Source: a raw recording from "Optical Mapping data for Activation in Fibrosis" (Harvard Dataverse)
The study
The authors optically mapped electrical activation in paced atria from 7 animals, 3 controls and 4 with a history of persistent atrial fibrillation, each paced from four sites, to compare activation in the two groups.

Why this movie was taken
It is one recording of that collection, not chosen for what it shows. It views the epicardium of the left atrial roof of an isolated, perfused control goat heart, with voltage dye di-4-ANEPPS and blebbistatin to suppress contraction. Pacing is from the 'bottom' electrode (AV-groove side; may not match the screen side): regular S1 beats every 500-600 ms, then one premature S2. Stimulus instants are not given. The authors' analysis windows, from movie start, are 20-170 ms (last S1) and 220-370 ms (S2; listed coupling 170 ms, unverified). Left: raw fluorescence. Right: same field, -dF/F against the first 40 ms, black -0.4% to white 4.2%, brighter = depolarised, Gaussian-smoothed. Dim areas are noisy; drift and motion are uncorrected. Field 17 x 17 mm; 500 frames, 2.00 ms each, 6.080-7.080 s of a 10 s recording. Contrast is fixed.

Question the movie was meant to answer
When, where and in what pattern does the mapped tissue depolarise and recover around the last S1 and the S2 stimulus?

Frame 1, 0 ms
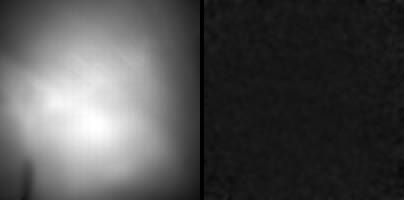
The atrial myocytes of this left atrial roof form an electrically coupled sheet, and at the moment they are between beats, resting and waiting for the last S1. In the -dF/F map the whole field is uniformly near zero, with no patch of depolarised tissue. Because the baseline is the mean of the first 40 ms, this shows an absence of local activity rather than an absolute resting voltage.

In working atrial muscle generally, inward K+ current (IK1) holds cells near -80 mV. A stimulus opens Na+ channels, and current passes through gap junctions, mostly at cell ends, so the wave runs faster along the fibres than across them. Ca2+ current then sustains a short plateau before K+ currents repolarise the cell and Na+ channels recover. Di-4-ANEPPS in the membrane reports this voltage, while blebbistatin blocks myosin so that contraction adds little motion.

The raw image shows uneven dye and illumination over curved epicardium, with faint oblique streaks that may be muscle bundles; its brightness is not a voltage map. The dark finger at one edge is possibly an electrode or its lead.

The premature S2 will test whether tissue barely out of refractoriness still conducts, and whether it does so more slowly or by another route, in a heart without a history of AF.

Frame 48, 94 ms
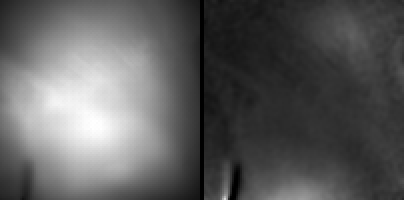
The last S1 beat is now reaching the mapped tissue, and it appears in two separate places. The sheet stays at baseline through 78 ms. By 94 ms myocytes along the lower edge are clearly depolarising, while a fainter oblique area has begun to rise in the far upper corner, with weakly raised tissue between. The lower edge fits a wave entering from the "bottom" electrode, although that label may not match this side.

One front crossing the epicardium should have brightened the middle before the far corner. The upper area therefore probably received the impulse by another path, either a deeper bundle breaking through or a wave coming around from outside the field. The dim signal across the middle may be early depolarisation of deeper myocytes, or scattered light.

The paired bright and dark stripes on the finger from 48 ms are a shift of that object, not voltage. No myocyte in view had fired by then, so the movement probably has a mechanical source outside the mapped tissue.

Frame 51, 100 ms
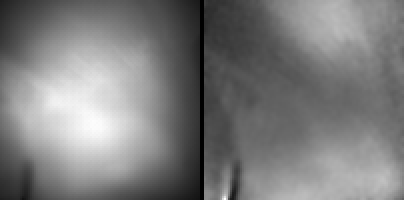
The last S1 wave is now invading the sheet from both sides, and two activated regions are closing on tissue that has not yet fully depolarised. In 6 ms the upper area has gone from a faint rise to strong depolarisation. It has also widened, with its inner border running obliquely, roughly parallel to the streaks in the raw image. If those streaks are muscle bundles, this fits faster conduction along the fibres than across them.

The lower region has spread sideways into the adjacent corner and begun to move inward. Its edge covered several millimetres in 6 ms, an apparent speed near 1 m/s, which would be overestimated if part of the wave arrived from below.

The upper area strengthened while the band between stayed dimmer, which supports separate arrival there. That band and the side above the finger are also rising, smoothly and without a sharp front, probably from deeper myocytes or light scattered from activated neighbours.

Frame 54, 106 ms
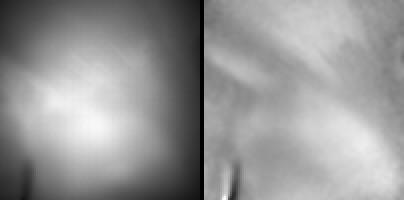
The last S1 wave is now recruiting myocytes along muscle bundles, and a third activated area has appeared. A narrow strip near the left edge, barely above its surroundings at 102 ms, depolarises by 106 ms and extends several millimetres toward the centre. Tissue on either side rises most steeply about 2-4 ms later, so the strip probably received the impulse through a bundle entering from outside the field or surfacing from a deeper layer. The lead is small, close to the 2 ms sampling.

The strip, the tongue growing from the upper region and the border of the lower region all run obliquely, close to the raw streaks. The upper region's inner border advances across the streaks at only about 0.5 m/s, among the slowest fronts here, which strengthens the case for preferential conduction along fibres, though anatomy is not shown directly.

The lower front, moving inward at about 0.7 m/s, has nearly met the upper tongue. Myocytes in the lower middle have already fired with it: they pass half of their own peak near 98 ms and look dim only because their dye signal is small. The signal between regions is also rising everywhere, consistent with depolarisation at depth plus scattered light.

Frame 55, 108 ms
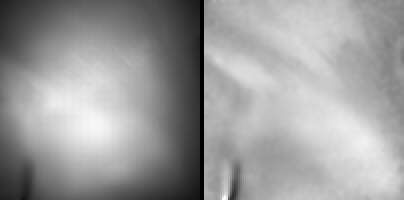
The separately activated regions are now joining as the remaining myocytes between them fire. Over these 2 ms the strip mainly depolarises further along its existing length, with only slight lengthening and widening. Its cells therefore fire almost together, as expected if the impulse runs fast along one bundle or surfaces along it from below; the movie cannot separate these.

The strip's lower border hardly moves and stays sharp, while tissue just beneath it lags, at about 80% of its own peak against 89% in the strip. Spread across that border is probably slow because side-to-side coupling is weaker, or because a separate bundle lies there; a slightly smaller dye signal beneath it adds to the contrast.

At the strip's inner end, central tissue has risen to link it with the lower region, so the wavefronts are probably meeting there, after which refractory tissue would stop them. The band between strip and upper region, continuing into the upper left, is also filling in but is the last tissue to fire. The lower middle and far right are dim yet already fully depolarised relative to their own peak.

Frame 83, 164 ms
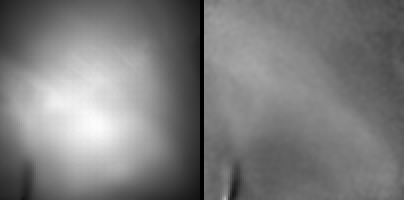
The whole mapped sheet has finished firing for the last S1 and is now repolarising. By 118 ms the band between the strip and the upper region had joined them in one depolarised belt. From there the signal falls smoothly, with no flat plateau and no sharp recovery front. By 164 ms most areas keep roughly half to two-thirds of their peak signal, so K+ currents are probably outweighing a declining Ca2+ current, giving the short, triangular action potential typical of atrium.

The upper region, activated early, fades ahead of the belt's left part, which filled in late. This suggests recovery partly follows activation order, blurred because coupled neighbours pull one another toward the same voltage.

The lower-middle pocket and far right reach only about 60-70% of the belt's peak signal, yet they decline in step with the rest, so their dimness reflects smaller dye signals rather than late firing.

With cells still half depolarised, most Na+ channels should remain inactivated and the tissue largely refractory.

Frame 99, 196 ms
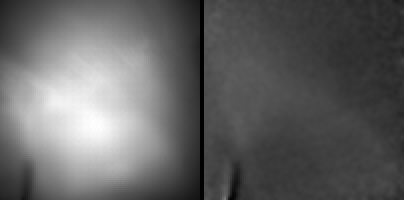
The atrial sheet is in the later part of repolarisation. Over these 32 ms the voltage signal falls by about half or more everywhere, smoothly and with no new activation, yet every region is still above baseline about 90-100 ms after it fired. As the membrane turns negative, delayed-rectifier K+ current and then a growing IK1 probably do most of the work while Ca2+ current shuts off.

Recovery is uneven. The upper and right parts come closest to baseline, while the most depolarised tissue shifts from the upper part of the belt to the left-central area above the finger. Those myocytes fired no later than the strip or the upper left, so late firing cannot explain their lag; a longer local action potential fits better. Half-recovery spans only about 16 ms across the sampled regions, but their final return is spreading out to about 25 ms, so coupling between neighbours smooths the pattern without making the sheet recover together.

Na+ channels should be starting to recover, but the movie cannot show whether the tissue is excitable yet. If the listed 170 ms coupling is right, S2 should find it more fully repolarised than this.

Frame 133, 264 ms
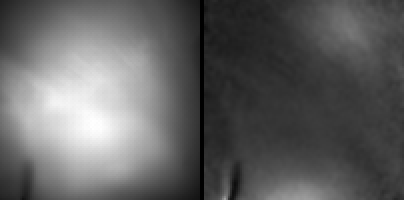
The premature S2 impulse is now entering an atrial sheet that has only just recovered. The last S1 signal drained away without new activation and was close to baseline by about 242 ms, fading last in the left-central tissue above the finger. Measured to 90% recovery, the S1 action potential lasted about 115-140 ms, typically 120 and longest in that left-central tissue, so most cells get roughly 35-55 ms near rest before S2, and the slowest about 30 ms. The sheet was still quiet at 252 ms; by 264 ms, myocytes at the lower edge and in the far upper area are both depolarising, while the upper left remains near baseline.

Both S1 entry routes therefore still conduct. Arrival here falls about 169-170 ms after S1, supporting the listed coupling and leaving little room for extra delay en route. The lag is the same at the two entry sites to within half a millisecond, so the balance between routes has not measurably shifted; the upper area looks further along only because its upstroke is so steep that a 1 ms lead brightens it visibly. Enough Na+ channels have evidently recovered at both sites to fire; slower spread across the sheet remains to be tested.

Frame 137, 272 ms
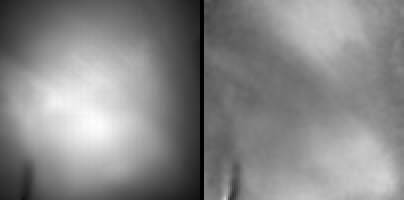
The premature S2 wave is spreading inward from both entry sites, and the sheet is repeating much of its S1 activation sequence. The lower region extends about 5 mm inward and sideways in 8 ms, an apparent speed near 0.6 m/s. That is similar to the rough S1 estimates, so there is no obvious slowing here, although arrival from below could again inflate the figure. Enough Na+ channels have probably recovered to keep the upstroke and its local current strong.

The upper region strengthens and widens while its tongue lengthens toward the lower right. Its oblique inner border again follows the raw streaks, supporting bundle-guided spread under both S1 and S2. Near the left edge, a faint strip is only just emerging, much as it was about 170 ms earlier at 102 ms, so this third route is probably conducting too.

Myocytes in the band between are still behind; its smooth rise again fits deeper activation or scattered light. Slowing there remains untested.

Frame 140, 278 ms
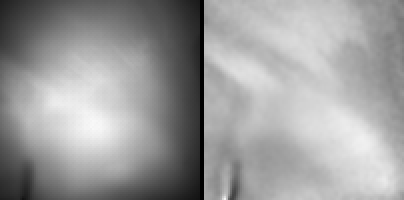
The premature S2 wave is now firing the third route and joining the separate activated regions, at almost the same pace as S1. The strip near the left edge was barely visible at 272 ms; its myocytes are clearly depolarising by 276 ms, and by 278 ms its inner end is linked through central tissue to the lower region. The equivalent S1 stages came at 102, 106 and 108 ms, so the lag stays near 170 ms. Na+ current and coupling along this bundle have therefore recovered enough for conduction without measurable delay, within the 2 ms sampling.

The strip lengthens by roughly 2 mm between 274 and 276 ms, an apparent speed near 1 m/s, though surfacing from below could mimic this. Its lower border again stays sharp with lagging tissue beneath, which suggests a fixed structural boundary rather than local refractoriness.

The lower region has met the upper tongue, and the upper region has spread toward the upper left. Only a narrow band between it and the strip still clearly lags, so cross-fibre slowing there remains possible.

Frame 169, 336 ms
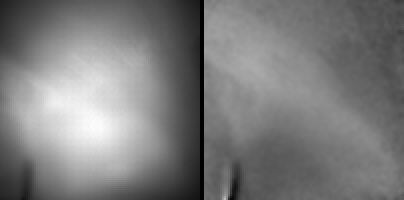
The premature S2 impulse has now fired the whole mapped sheet, and the myocytes are repolarising. By 288 ms the last lagging band, between the strip and the upper region, is as depolarised as its neighbours. S1 reached that stage by 118 ms, and the band passes half of its peak about 169 ms after it did in S1, the same lag as elsewhere to within about 1 ms. So even here, where the wave probably crosses fibres, S2 is not measurably slowed.

The signal then falls smoothly, with no plateau or second activation, so this S2 shows no sign of re-entry here. At 336 ms most areas keep about half to two-thirds of peak, close to S1 at 164 ms, and the upper and right parts again fade ahead of the belt's left part. K+ currents are probably outweighing declining Ca2+ current on a similar schedule. Premature beats often have shorter action potentials, but late repolarisation must decide that.

One refinement: the strip's lower border persists during recovery, so its contrast partly reflects lasting differences in signal size, not only delayed conduction.

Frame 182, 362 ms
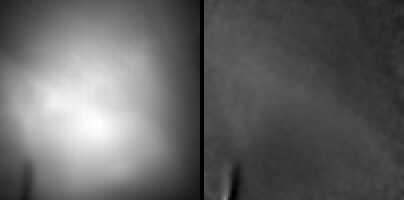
The atrial sheet is in late repolarisation after S2, following nearly the same course as after S1. Between 336 and 362 ms the voltage signal falls smoothly by more than half across most of the field, yet every region stays above baseline about 80-100 ms after firing. Rising IK1, adding to delayed-rectifier K+ current, probably drives this phase. No new depolarisation appears, so re-entry remains absent here.

The upper right is closest to rest, and the remaining depolarisation settles into the left-central tissue and inner belt, as at 196 ms after S1. The strip's lower border almost disappears: tissue beneath it was dimmer at 336 ms but now nearly matches the strip. A pure difference in signal size would keep the same proportion, so these myocytes probably recover later as well, consistent with their late firing.

The decline may be slightly quicker than after S1, but baseline drift could produce so small a difference. Any action-potential shortening is therefore modest at most.

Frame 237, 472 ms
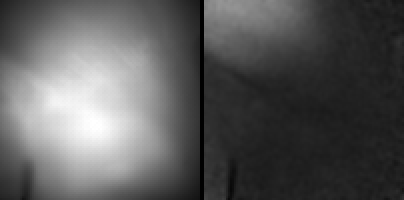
A new, unscheduled-looking wave is entering from the upper left, tissue that fired relatively late in both paced beats. After S2, most myocytes were near rest by about 380-398 ms, suggesting an action potential of roughly 110-125 ms, modestly shorter than after S1, though drift could contribute. The sheet then stayed quiet through 454 ms; by 472 ms the upper left is clearly depolarised while the lower edge and far upper right remain near baseline.

This beat comes about 200 ms after S2 reached the field, and its different route argues against simple capture from the same electrode. An ectopic focus, sinus activity or re-entry outside the field could explain it; this view cannot separate them.

The oblique dark line below, deepest around 436-454 ms, is probably slight tissue motion at a raw-fluorescence edge, not hyperpolarisation. It lies close to the strip's lower border, so some of that border's later contrast may also have been motion.

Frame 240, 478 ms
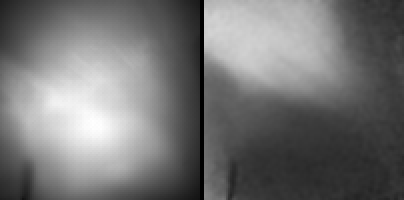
The unscheduled wave is sweeping from the upper left across the sheet, reversing part of the paced sequence. Myocytes in the band between the strip and the upper region, which fired last in the paced beats, now depolarise early, while the far upper right lags at about a third of its own peak. The rightward front advances about 5 mm in 6 ms, roughly 0.8 m/s, so Na+ channels there have evidently recovered enough for normal-looking spread.

At the left part of the strip's lower border the front slows from over 1 m/s to about 0.4 m/s. Slower spread at this line in a third beat, despite a new wave direction, supports a fixed boundary with weaker side-to-side coupling, although unequal signal size or slight motion may sharpen it. Tissue beneath is not blocked: it has already risen to about 40% of its own peak.

The lower left corner beside the finger is further ahead, near two-thirds of its peak, while the left edge between it and the border is still below half. The wave has therefore entered there separately, probably around the boundary or from outside the field. The origin remains unresolved: ectopic, sinus or re-entrant.

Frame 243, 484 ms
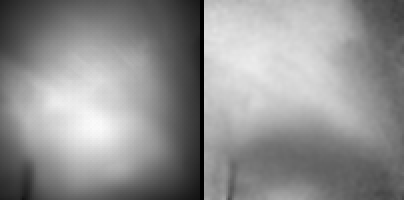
The unscheduled wave is closing on the lower middle from several sides, so, like the paced beats, it reaches this sheet by more than one route. The main front runs about 5 mm downward in 6 ms, roughly 0.8 m/s. The bright tongue pointing to the lower right mostly marks tissue with a large dye signal: relative to local peak the front is nearly straight and does not run ahead there, so this beat gives no clear sign of faster conduction along the streaks. Myocytes toward the lower right corner are in fact the least depolarised.

Tissue beneath the strip's lower border passes half of its peak near 479 ms, about 4 ms after the strip and nearly 3 mm beyond it. That is only 1-2 ms slower than spread elsewhere along this front, so the border slows this wave slightly rather than blocking it. Activity from the lower left corner has spread up the left edge to meet the main front.

At the lower edge, a separate area appears by 482 ms and strengthens by 484 ms, slightly ahead of the tissue just above it. It probably surfaced from depth or came around outside the field; its place near the paced entry does not show capture. The far upper right still lags, and the origin remains unresolved.

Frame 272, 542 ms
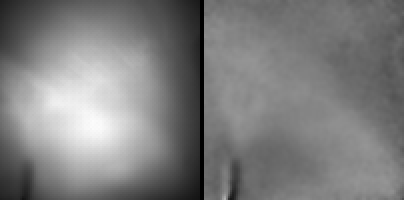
The unscheduled wave has now fired the remaining tissue, and the sheet is repolarising without a second wave. By 494 ms the lower middle and lower right, largely unfired at 484 ms, are depolarised, the lower right corner last of all at about 486-487 ms. The main front and the separate lower-edge area have merged there, so the fronts probably met and died out against refractory cells.

From then the signal falls smoothly, to roughly 55-65% of peak across the field by 542 ms, some 50-70 ms after firing. S1 was at a similar level at 164 ms, so K+ and Ca2+ currents are probably following much the same course.

The lower right, among the last to fire, stays slightly more depolarised than the upper left, as activation order predicts. The upper right also fired late, and although it looks closest to rest, it keeps about 63% of its own peak, among the highest values in the field. Its dimness is a small dye signal; its late firing was real.

The left-central tissue keeps as much even though it fired several milliseconds earlier, and the dim lower-middle pocket is near 55%, so it too simply gives a small signal. Single ectopic beat or outside re-entry remains undecided.

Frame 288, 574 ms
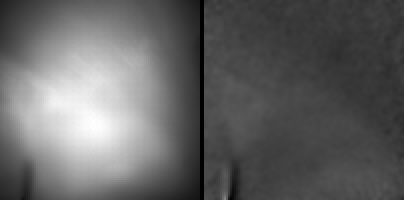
The sheet is in late repolarisation after the unscheduled beat, and no new wave has entered. Between 542 and 574 ms the voltage signal falls by about half or more everywhere, smoothly, yet remains above baseline about 80-100 ms after firing. That matches the stage reached at 196 and 362 ms, so the same late K+ currents are probably at work whatever started this beat.

The upper left, first to fire this time, now sits at about 23% of its peak, below the left-central tissue beneath the strip's border at about 33%, which fired roughly 8 ms later. The lower right, also late, stays slightly raised. Activation order therefore shapes recovery here. However, left-central tissue recovers last in all three beats although the wave direction changed, so a longer local action potential must contribute; slight motion could sharpen the border. The upper right looks lowest only because its dye signal is small: relative to its own peak it is near 28%, not ahead of earlier-fired tissue.

Continued re-entry at the preceding 200 ms interval would bring another wave near 670 ms; quiet then would weaken that explanation.

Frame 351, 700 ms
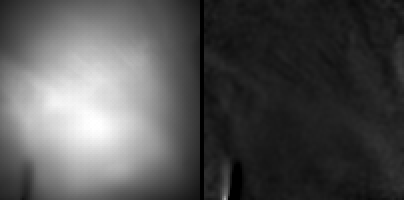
The atrial sheet has completed repolarisation after the unscheduled beat and stays at rest. The voltage signal drains smoothly, with the upper and right tissue near baseline by about 596-616 ms and the left-central myocytes last, by about 636 ms. That suggests a local action potential of roughly 120-150 ms. IK1 probably now holds these cells near their resting voltage, with Na+ channels available again.

No wave appears near 670 ms, which weakens continued re-entry at the preceding interval and favours a single beat, ectopic or sinus, although slower or terminated re-entry outside the field remains possible. At 658 ms the sheet matches its starting baseline almost uniformly, so drift looks small and is a less likely explanation for the slightly shorter action potential after S2.

By 700 ms paired light and dark streaks have developed along tissue texture and the finger's stripes have returned. This is probably tissue motion, perhaps from muscle contracting outside the field, not depolarisation. The dark line at the strip's lower border recurs at 616 ms and is bright by 700 ms, which supports motion there too.

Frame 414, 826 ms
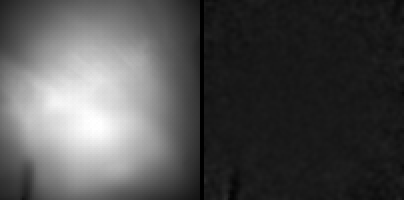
The atrial sheet stays electrically at rest, so nearly 200 ms have now passed since recovery from the unscheduled beat without another wave. The faint raised streaks along the right side persist to about 720 ms, weaken by 742 ms and are gone by 784 ms, along with most of the finger's stripes. They never form an advancing front, which fits tissue shifting and relaxing back rather than myocytes firing. The motion peaks well over 200 ms after the last atrial wave arrived, so it may come from ventricular contraction pulling on the atrium, but the ventricles are out of view.

About 350 ms after that wave entered, the silence further weakens ongoing re-entry, unless its cycle is longer or it no longer reaches this sheet. A regular 500-600 ms beat counted from S1 is also missing, consistent with pacing pausing after S2. With IK1 probably holding them at rest, these myocytes show no spontaneous firing here. The near-uniform return to baseline again indicates little drift.

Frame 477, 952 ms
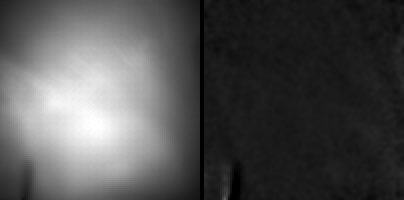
The atrial myocytes remain at rest, about 480 ms after the unscheduled wave entered. The voltage signal stays near baseline everywhere, with no advancing front. A pause this long is well beyond the usual atrial re-entry cycle, so sustained re-entry reaching this sheet is now very unlikely. A single ectopic beat still fits, as does a slow sinus rhythm whose next beat is not yet due.

The tissue does move again. The finger's stripes return by 848 ms, and faint diagonal bands along the right side strengthen to about 888-910 ms, then fade by 952 ms while the finger stays displaced. These bands stay in place, parallel to the tissue texture, and reach only a small fraction of an action potential's signal, so they are not depolarisation.

This is the fifth such displacement, each of only some 10-15 micrometres, and they have come every 175-220 ms whether or not an atrial wave came first. The movement therefore probably has its own source, such as ventricles beating on their own or pulsatile perfusion.

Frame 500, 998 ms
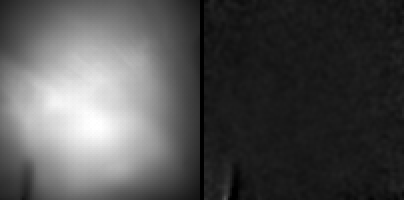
The atrial sheet ends the recording at rest, with no wave for about 530 ms after the unscheduled beat entered. The voltage signal stays at baseline, and the finger's stripes weaken but do not vanish, as expected if the tissue is relaxing after its last movement. Resting myocytes need an outside impulse to fire, and none arrives. This again fits a single ectopic or slow sinus beat rather than sustained re-entry, but the movie cannot identify the source.

Taken together, the last S1 and S2 entered from the lower edge, the far upper area and then the left strip, and filled the field within about 25 ms. S2 arrived about 170 ms later by the same routes without clear slowing, so Na+ channels and coupling had recovered enough for near-normal conduction. Both beats recovered smoothly over roughly 110-140 ms, generally latest in the left-central tissue, and no re-entry appeared in this field. One control recording cannot show how fibrillation history changes this.

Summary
Atrial myocytes form an electrically coupled sheet: Na+ current and gap junctions carry each impulse, Ca2+ current briefly sustains depolarisation, and K+ currents restore rest. Di-4-ANEPPS shows only the resulting voltage; the currents are inferred from other work.

The sheet rested until about 86 ms. By 94 ms the last S1 had entered at the lower edge and far upper area, and by 106 ms along an oblique left strip; the field was depolarised by 118 ms and near rest by about 242 ms. The premature S2 appeared by 264 ms, repeated this sequence 169-170 ms later at every place and filled the field by 288 ms. Most tissue was near rest by 380-398 ms.

An unscheduled-looking wave had entered from the upper left by 472 ms, and separately at the lower left corner by 478 ms. It slowed slightly at the strip's lower border, met activity from the lower edge, filled the field by 494 ms with the lower right last, and recovered by about 636 ms. The tissue then stayed electrically quiet to 998 ms, with only slight motion that recurred about every 200 ms.

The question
The movie answers this largely. The activation pattern is clear: S1 (94-118 ms) and S2 (264-288 ms) each enter at several sites, spread obliquely and merge, with the upper left and the band between strip and upper region last. Half-maximal activation spans about 12.5 ms across the field in both beats, and the S1-S2 lag varies by only about 1.5 ms, so S2 is not measurably slowed. The slowest fronts run at about 0.5 m/s, roughly across the streaks.

Recovery is smooth (164-242 and 336-398 ms) and latest in left-central tissue. To 90% recovery, action potentials last typically about 121 ms after S1 (113-141 ms) and 114 ms after S2 (most 108-128 ms), so S2 shortens them by only a few milliseconds. Dim areas, such as the lower middle and far right, have small dye signals rather than late firing in the paced beats. Stimulus times, deep pathways and actual fibre directions are not shown, and one control cannot test the effect of fibrillation.

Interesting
1. One paced impulse reaches this sheet through separate areas, in the same order for S1 and S2. Deep bundles surfacing, or routes around the field, could explain it; breakthrough from the endocardial bundle network to the epicardium is described during human atrial fibrillation [PMC7047215]. I am confident of the separate areas, not of their cause. Endocardial-epicardial mapping with fibre histology could decide.

2. Left-central tissue recovers last in all three beats, although the extra wave comes from another direction, and regional action potential durations keep nearly the same pattern. This points to a longer local action potential rather than late firing. Confidence is good for the pattern; microelectrode or channel-expression comparison would test the cause. Activation also lags at the strip's lower border just above, but by only 1-4 ms, near the sampling limit, and motion and unequal signals sharpen that line.

3. The extra wave arrives about 200 ms after S2 by a different route, and none follows for about 530 ms. It could be an ectopic or sinus beat, or brief re-entry outside the field. Another control in this collection, G19008, also shows further waves after S2 (about 150 ms later and again some 190 ms after that), so waves that follow S2 are not unique to this heart. The wave is certain, its source unknown. Stimulus logs, wider mapping and repeated S2 trials would show whether S2 triggers it.

